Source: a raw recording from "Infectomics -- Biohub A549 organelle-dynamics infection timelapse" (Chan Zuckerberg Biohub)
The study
Live human lung adenocarcinoma cells (A549) carrying a fluorescent organelle reporter and a viral-infection sensor are filmed on Mantis, a combined label-free and light-sheet microscope, to follow organelles over time with and without flavivirus infection. With this marker, uninfected cells (wells B1, B3) and cells given dengue virus at MOI 5 (wells B2, C2) were filmed.

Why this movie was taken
It is one of eight uninfected control fields, from well B3; no virus or vehicle was added. Top panel: fluorescence, green = SEC61B (endoplasmic reticulum), magenta = mCherry infection sensor. From general knowledge, not the record, such sensors are anchored in the endoplasmic reticulum and move into the nucleus when cut by the viral protease. Bottom panel: label-free phase of the same field, one plane. 0.189 µm per pixel; 125 frames, 10 min apart, from 4 h to 24.67 h after the plate's other wells were infected. Fluorescence is a projection that may not span the cells' whole depth, shown with gamma 0.7 and fixed contrast; the brightest parts can saturate. Bleaching, drift and focus are uncorrected. Fields of one well may overlap. The field was not chosen for any event.

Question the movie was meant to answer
Without virus, how do the endoplasmic reticulum marker, the sensor's location and brightness, and the cells' shape and behaviour change, if at all, over about 21 h?

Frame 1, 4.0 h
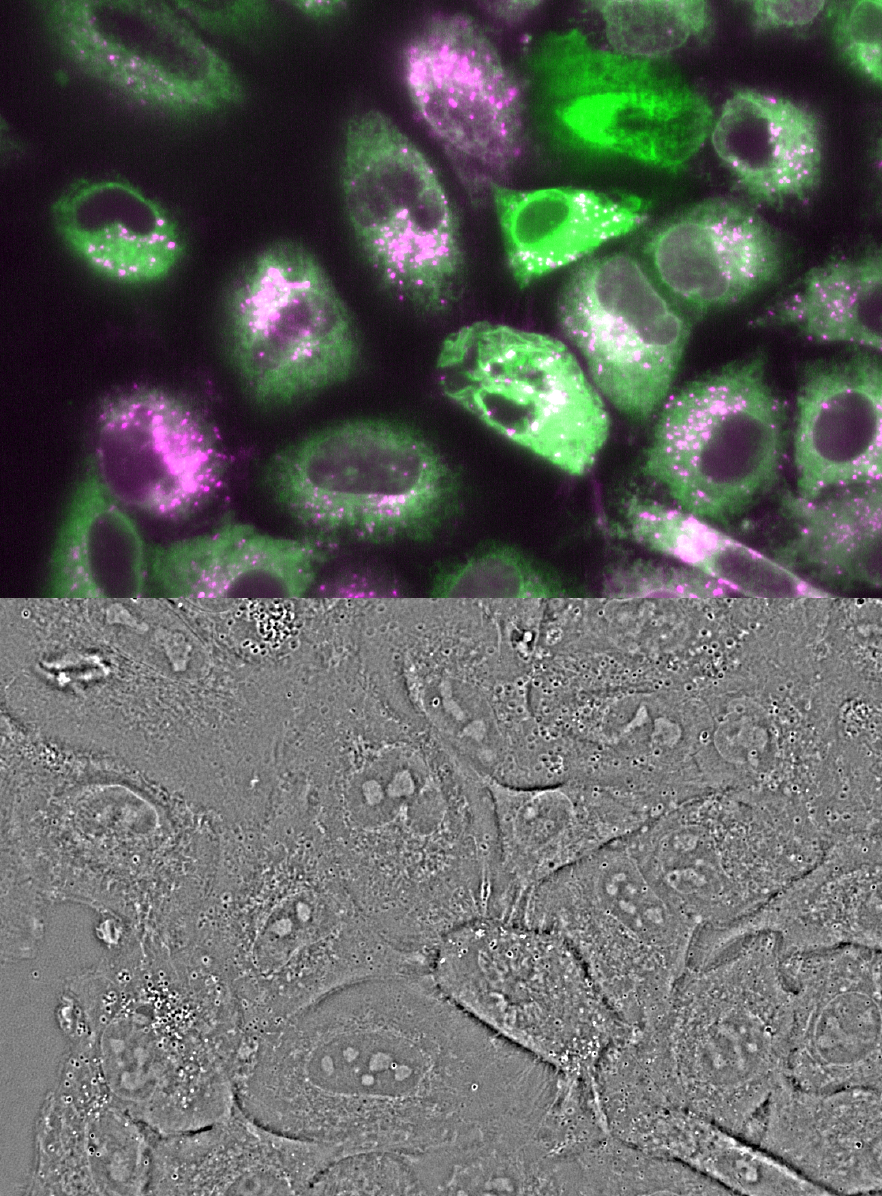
These A549 cells are lung adenocarcinoma epithelium, here forming a nearly closed monolayer with a bare patch along one edge. SEC61B, a tail-anchored subunit of the translocon that passes new proteins into the endoplasmic reticulum (ER), marks an ER that wraps each nucleus as its envelope, is dense beside it and thins toward the periphery. Dengue would replicate on these membranes, and its protease would be expected to cut the sensor and send mCherry to the nucleus. With no virus here, the movie tests how much ER, sensor and cell behaviour drift on their own.

At the start most cells look interphase and healthy: they are spread, with intact nuclei and prominent nucleoli in phase. SEC61B level varies greatly between neighbours, probably from unequal reporter expression. One strong expresser has pulled in to sharp margins that trail fine retraction fibres, and its ER lies in sheets around irregular dark zones instead of a smooth nucleus, so it is probably entering mitosis.

The sensor lies largely in juxtanuclear puncta rather than an even ER pattern. Uninfected cells in another well that appear to lack the sensor show no such puncta, so they are sensor rather than autofluorescence. They are probably lysosomes or autophagic compartments, since mCherry can be released from fusions there and resist degradation (PMC3931630). Many nuclei are sensor-poor, but a few carry a haze of both signals, which fits ER above or below the nucleus in projection better than cleavage. Nuclear haze and puncta therefore belong to the uninfected baseline.

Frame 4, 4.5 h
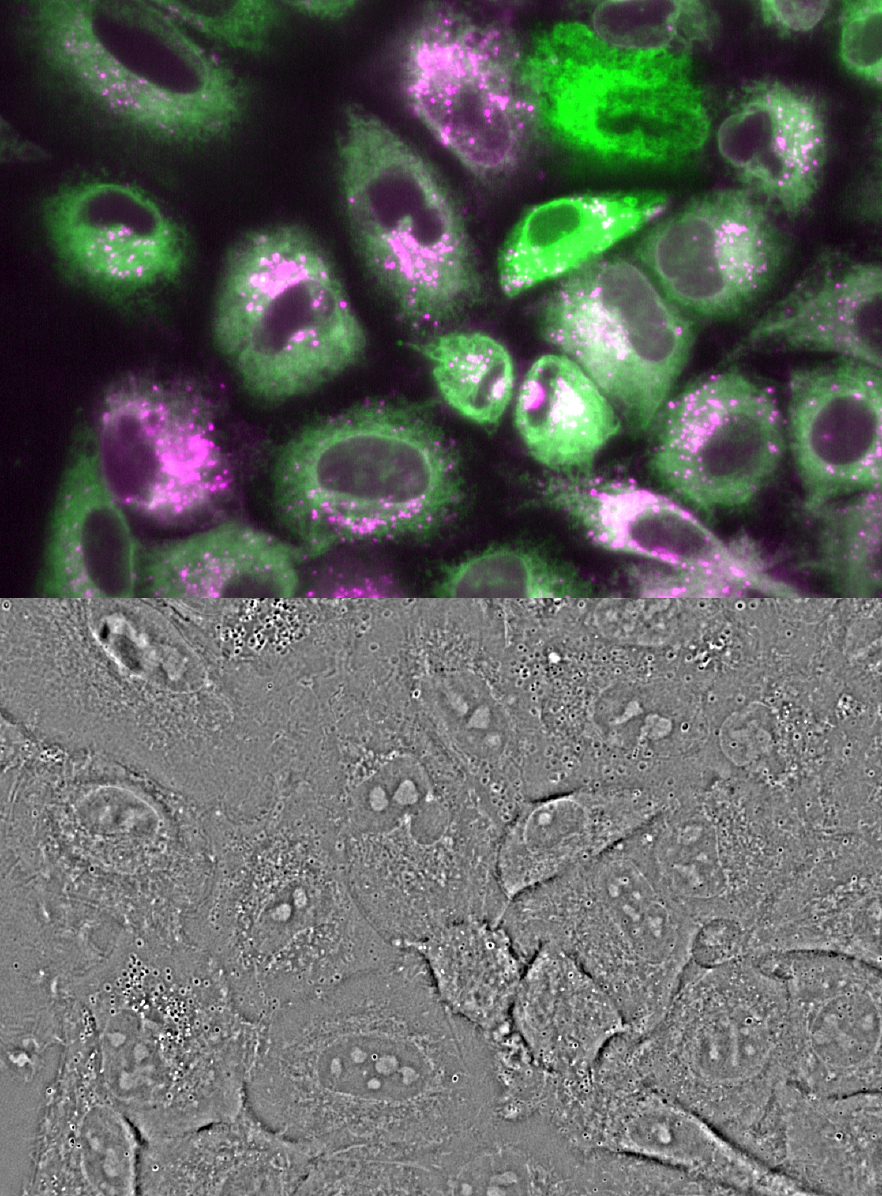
The strongly expressing cell divides, rebuilding its ER as two compact daughters. Its neighbours stay in interphase. The mother finishes retracting and rounds by 4.2 h, with SEC61B packed around one dark central zone, probably the chromosomes and spindle, which exclude membrane. By 4.3 h it has split into two rounded cells, so its sheet-like ER and dark gaps at 4.0 h belonged to mitotic entry. By 4.5 h they are starting to respread and SEC61B again outlines dark, nucleus-like spaces, consistent with ER wrapping the chromatin as the envelope re-forms.

Both daughters inherit sensor puncta, and each now has a larger sensor patch beside or over the new nucleus, on the side facing its sister. This could be clustered vesicles, sensor-rich membrane or sensor trapped in the nucleus; projection cannot separate these. Without virus, division alone can therefore bring sensor to the nucleus and mimic rounding from infection.

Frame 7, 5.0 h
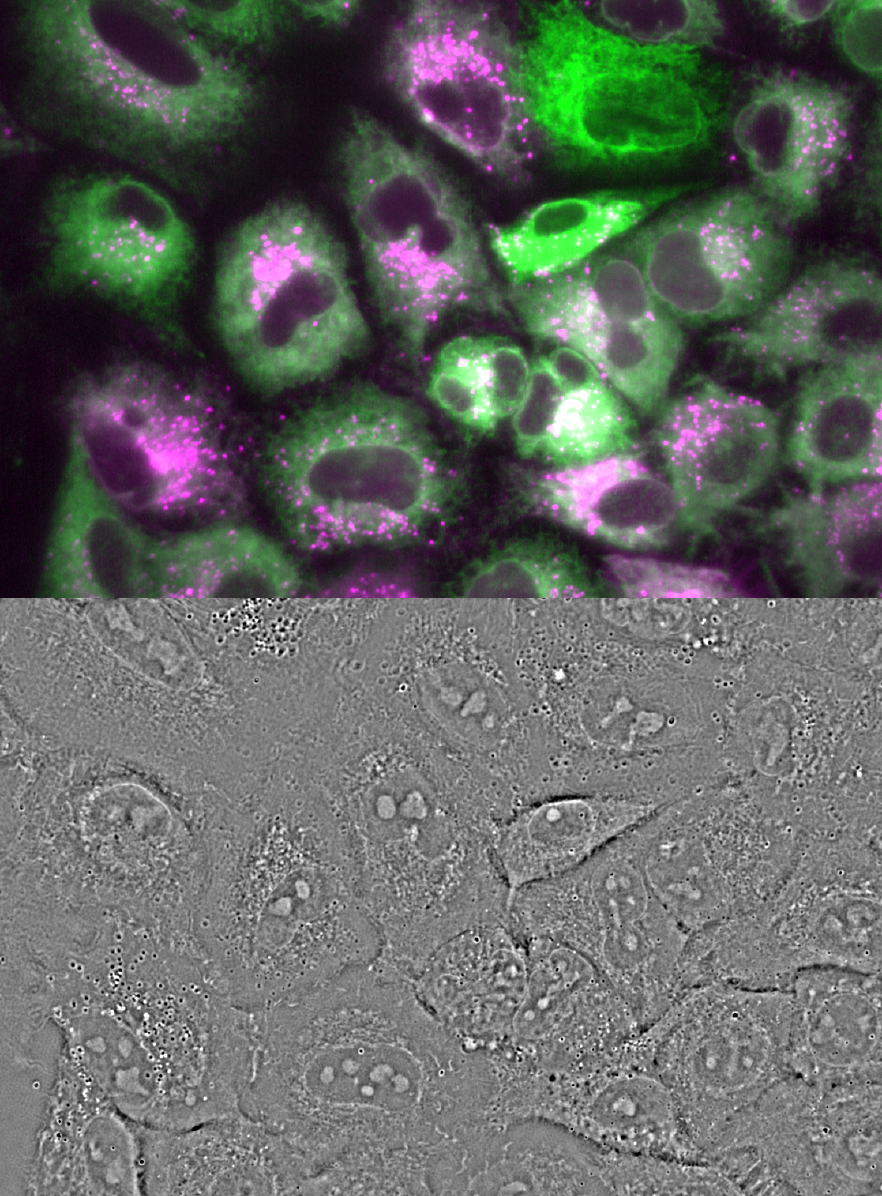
The two daughters are leaving mitosis and rebuilding interphase structure. SEC61B-marked ER now draws sharp envelope rims around enlarging dark nuclei, and by 5.0 h the daughters are flatter and at least one has nucleoli again in phase. Each shows two nuclear profiles beside a central sensor cluster. These could be lobes of one nucleus curved around the centrosome region, where lysosomes and Golgi gather, or separate nuclei left by uneven segregation.

The large sensor patches fade by 4.7 h and are essentially gone by 4.8 h, leaving sensor-poor nuclei. Trapped or cleaved nuclear sensor would be expected to persist, so my 4.5 h remark holds only for a brief perinuclear enrichment at mitotic exit.

The adjacent cell's nucleus pinches into two lobes over about 20 min while the cell stays spread with nucleoli intact, which suggests interphase deformation, perhaps by cytoskeletal forces, rather than division. The sensor-rich cell below the daughters retracts its long tail and rounds its nucleus, as a motile cell might.

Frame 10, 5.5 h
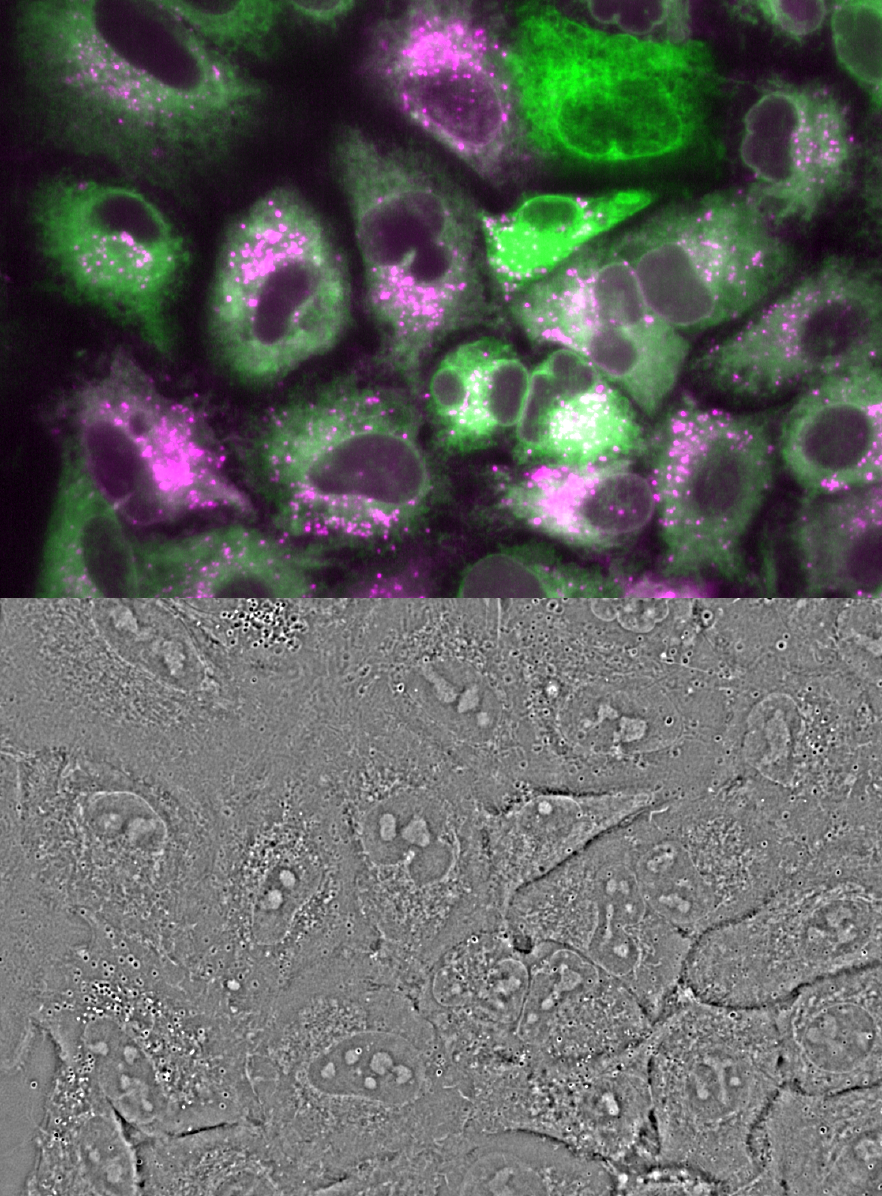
The daughters remain in early G1 and have respread little: SEC61B stays dense and sensor puncta stay clustered between the nuclear profiles. In one daughter the two profiles draw together into a crescent around the cluster, which favours a single nucleus wrapped around the centrosome region. In the other they remain apart, so a divided nucleus is still possible there.

Interphase nuclei keep remodelling. The broad nucleus beside the daughters goes from oblong to pear-shaped with its nucleoli intact. The notched nucleus above it keeps its cleft toward the puncta, with ER signal reaching into it. Cytoskeletal forces and crowding probably drive this.

The sensor-rich cell next to the strong, spread SEC61B expresser gains nuclear sensor haze by 5.5 h, with puncta over the nucleus; the spindle-shaped expresser similarly gains SEC61B signal there. Membrane shifting over the nucleus explains both better than sensor cleavage. Several cells on the side away from the bare patch acquire sharper margins in phase, probably from contraction or shifting contacts.

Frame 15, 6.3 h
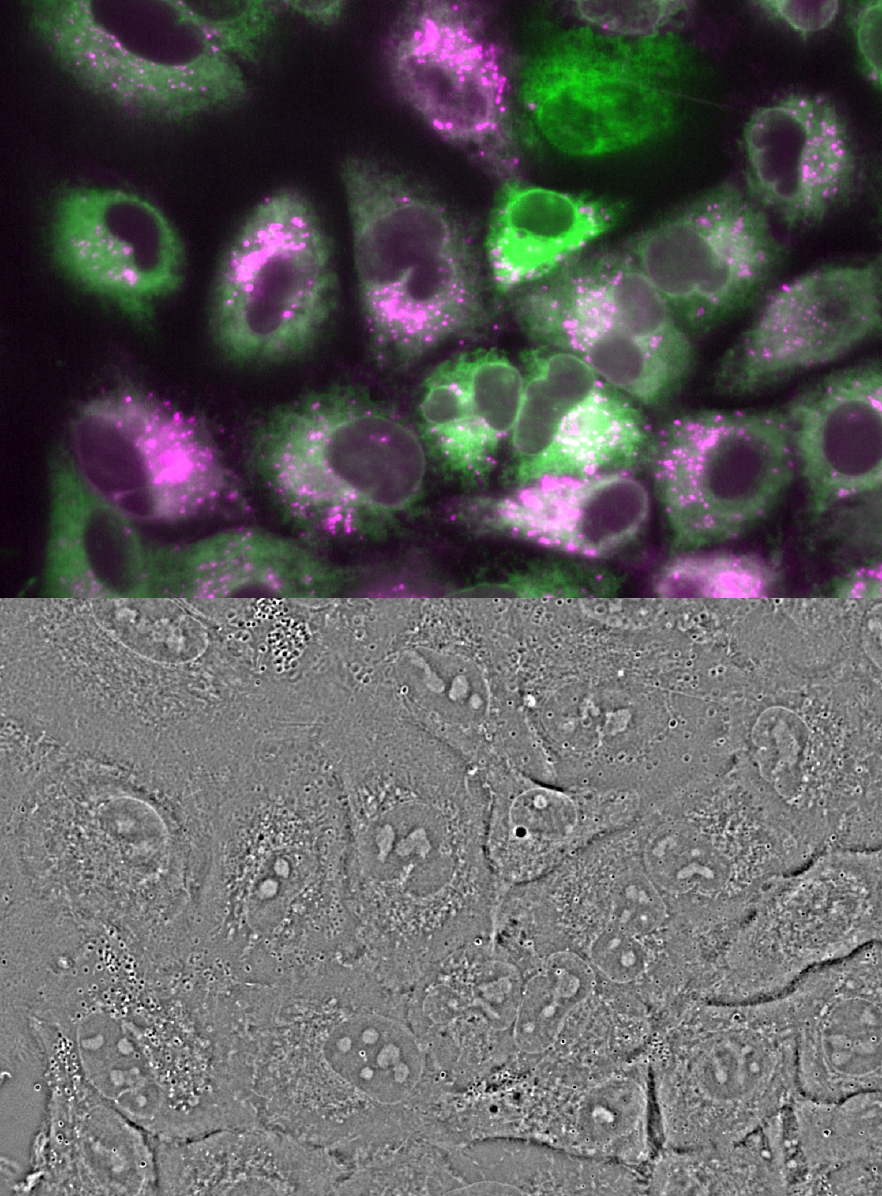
The two daughters go on flattening into G1 while their nuclei regain interphase shape. In the daughter beside the large sensor cluster, the two nuclear profiles merge into one continuous bean by 6.3 h, supporting a single nucleus bent around the centrosome region. Its sister keeps a small profile abutting a larger one, so a lobe or a micronucleus remains possible. Their SEC61B-marked ER now frays into lacy edges, consistent with tubules extending into spreading cytoplasm.

The spindle-shaped expresser draws in its long process and becomes compact, while its nucleus widens and loses some SEC61B haze, consistent with membrane shifting off it. A dark round body appears beside its nucleus in phase by 6.0 h, and similar ones appear in the sensor-rich cell below the daughters by 6.2 h; these are probably fluid-filled vacuoles, perhaps macropinosomes. That second cell re-extends a pointed process opposite its nucleus, so its earlier retraction was reversible motility. Sensor stays mainly in cytoplasmic puncta, with no sustained nuclear build-up evident.

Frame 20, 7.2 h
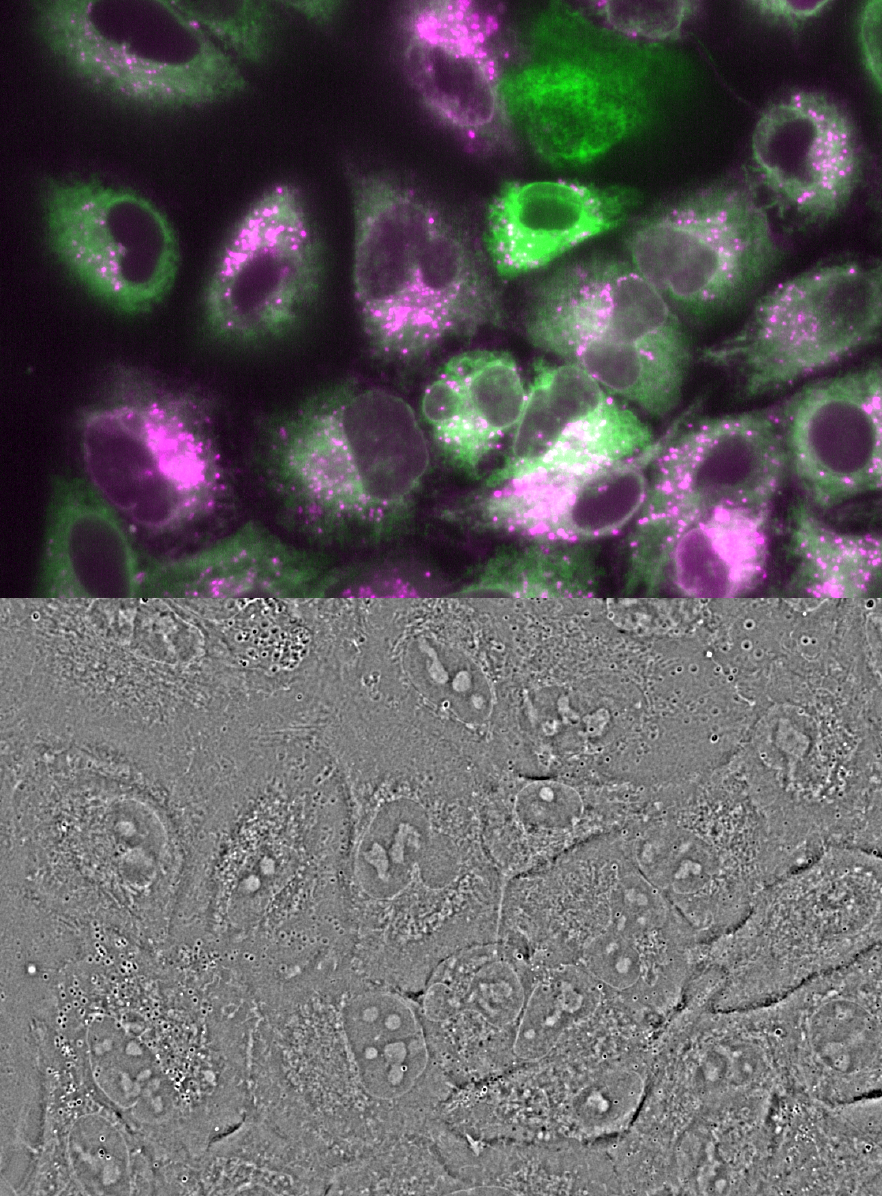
The monolayer is rearranging by cell movement and nuclear displacement, with no sign of sensor cleavage. A sensor-rich cell crawls in from the field's edge, reaching its neighbour by 7.2 h. That neighbour's nucleus shifts away, and the two cytoplasms appear to overlap in projection. The sharp phase margins around that neighbour fade, probably as cells spread over the gaps. The newcomer's nucleus stays darker than its cytoplasm, so its strong sensor signal is mostly cytoplasmic.

Beside the daughters, the broad nucleus moves to one end of its cell while ER and sensor puncta gather on the other side. Cytoskeletal pulling during polarisation probably drives this. In the sensor-rich cell near the spread SEC61B expresser, puncta clear from the nucleus to one pole, supporting overlap as the cause of its earlier haze.

The dark vacuoles in both cells are gone by 7.2 h, which fits transient macropinosomes, though they may have left the focal plane. One daughter still has its small nuclear profile, about three hours after division.

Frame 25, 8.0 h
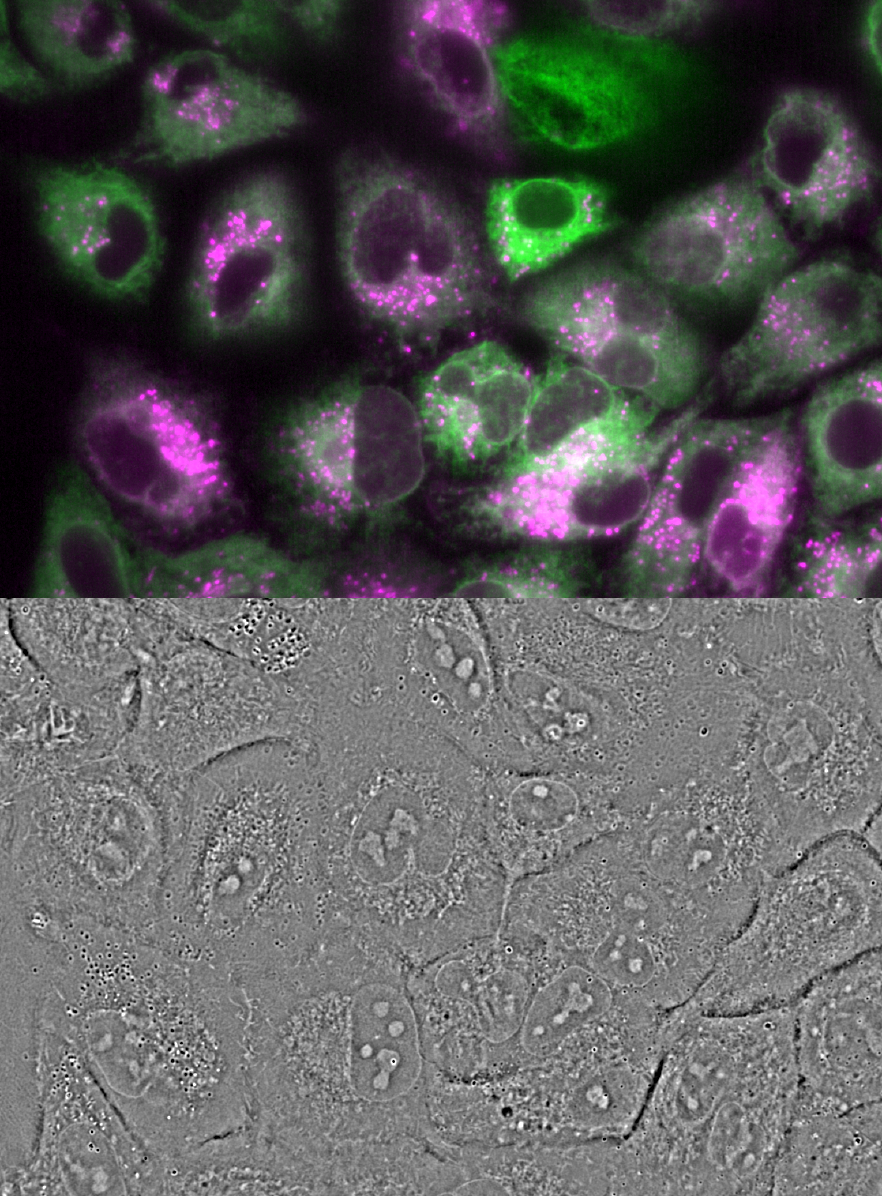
A second uninfected cell has divided, a weak SEC61B expresser in the corner of the field. Its nucleus is still enclosed at 7.2 h. By 7.5 h the cell is retracting and leaving fine retraction fibres anchored to the substrate, while an irregular dark zone in its ER replaces the smooth nucleus. At 7.7 h phase shows a bar-like plate within that zone, consistent with chromosomes aligned at metaphase. It has become two rounded, blebbing daughters by 7.8 h, and they are flattening again by 8.0 h. Blebs at mitotic exit probably reflect cortical tension and are not a sign of death. Both daughters inherit sensor puncta, now clustered close to the dark, re-forming nuclei, so again division brings sensor near the nucleus without virus.

In the earlier daughter, the small nuclear profile moves against the larger one, briefly forming a V before an ER-lined boundary is visible again. This favours lobes of one folded nucleus, without excluding a micronucleus.

A dark vacuole appears in the sensor-rich cell below by 7.3 h and shrinks by 8.0 h, supporting a recurrent process such as macropinocytosis.

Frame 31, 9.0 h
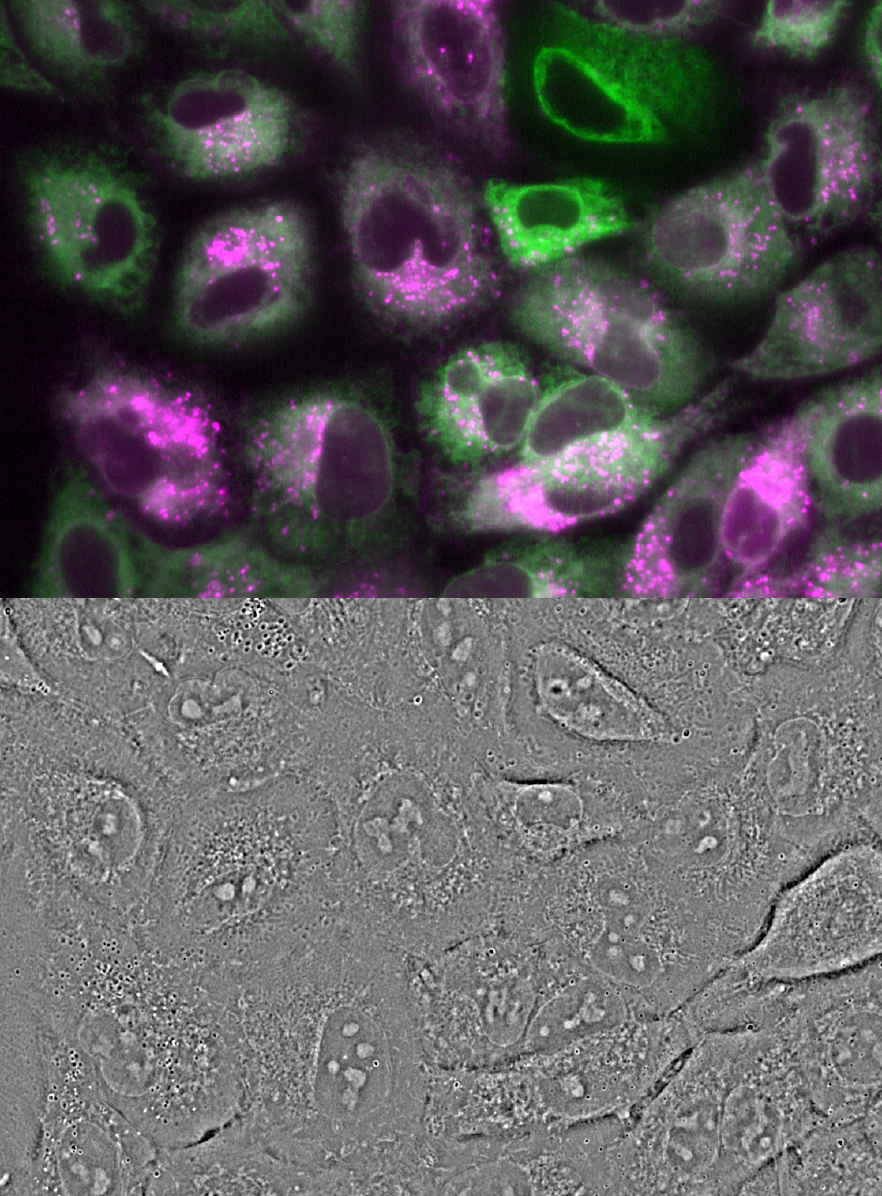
The second pair of daughters returns to interphase. By 9.0 h their nuclei are smoother and dark, nucleoli are visible in phase, and the sensor puncta that lay against or over re-forming chromatin gather beside the nucleus. This again makes the sensor's mitotic redistribution temporary. A short bright bar that persists between the sisters is probably a remnant of their cytokinetic bridge.

The strong, spread SEC61B expresser changes shape most. From 8.3 h its overlying ER haze clears, leaving a sharp envelope around a nucleus that tapers to a point by 9.0 h; its nucleoli remain, so this is not mitosis. Cell contraction or cytoskeletal pulling along one axis probably stretches it, though focus may add to the sharper rim.

The compact SEC61B expresser loses its thin tail by 8.5 h, probably by retraction. In the earlier daughter, the two nuclear profiles look joined near 8.3 h, then separate again by 9.0 h, so lobes and a micronucleus both remain possible.

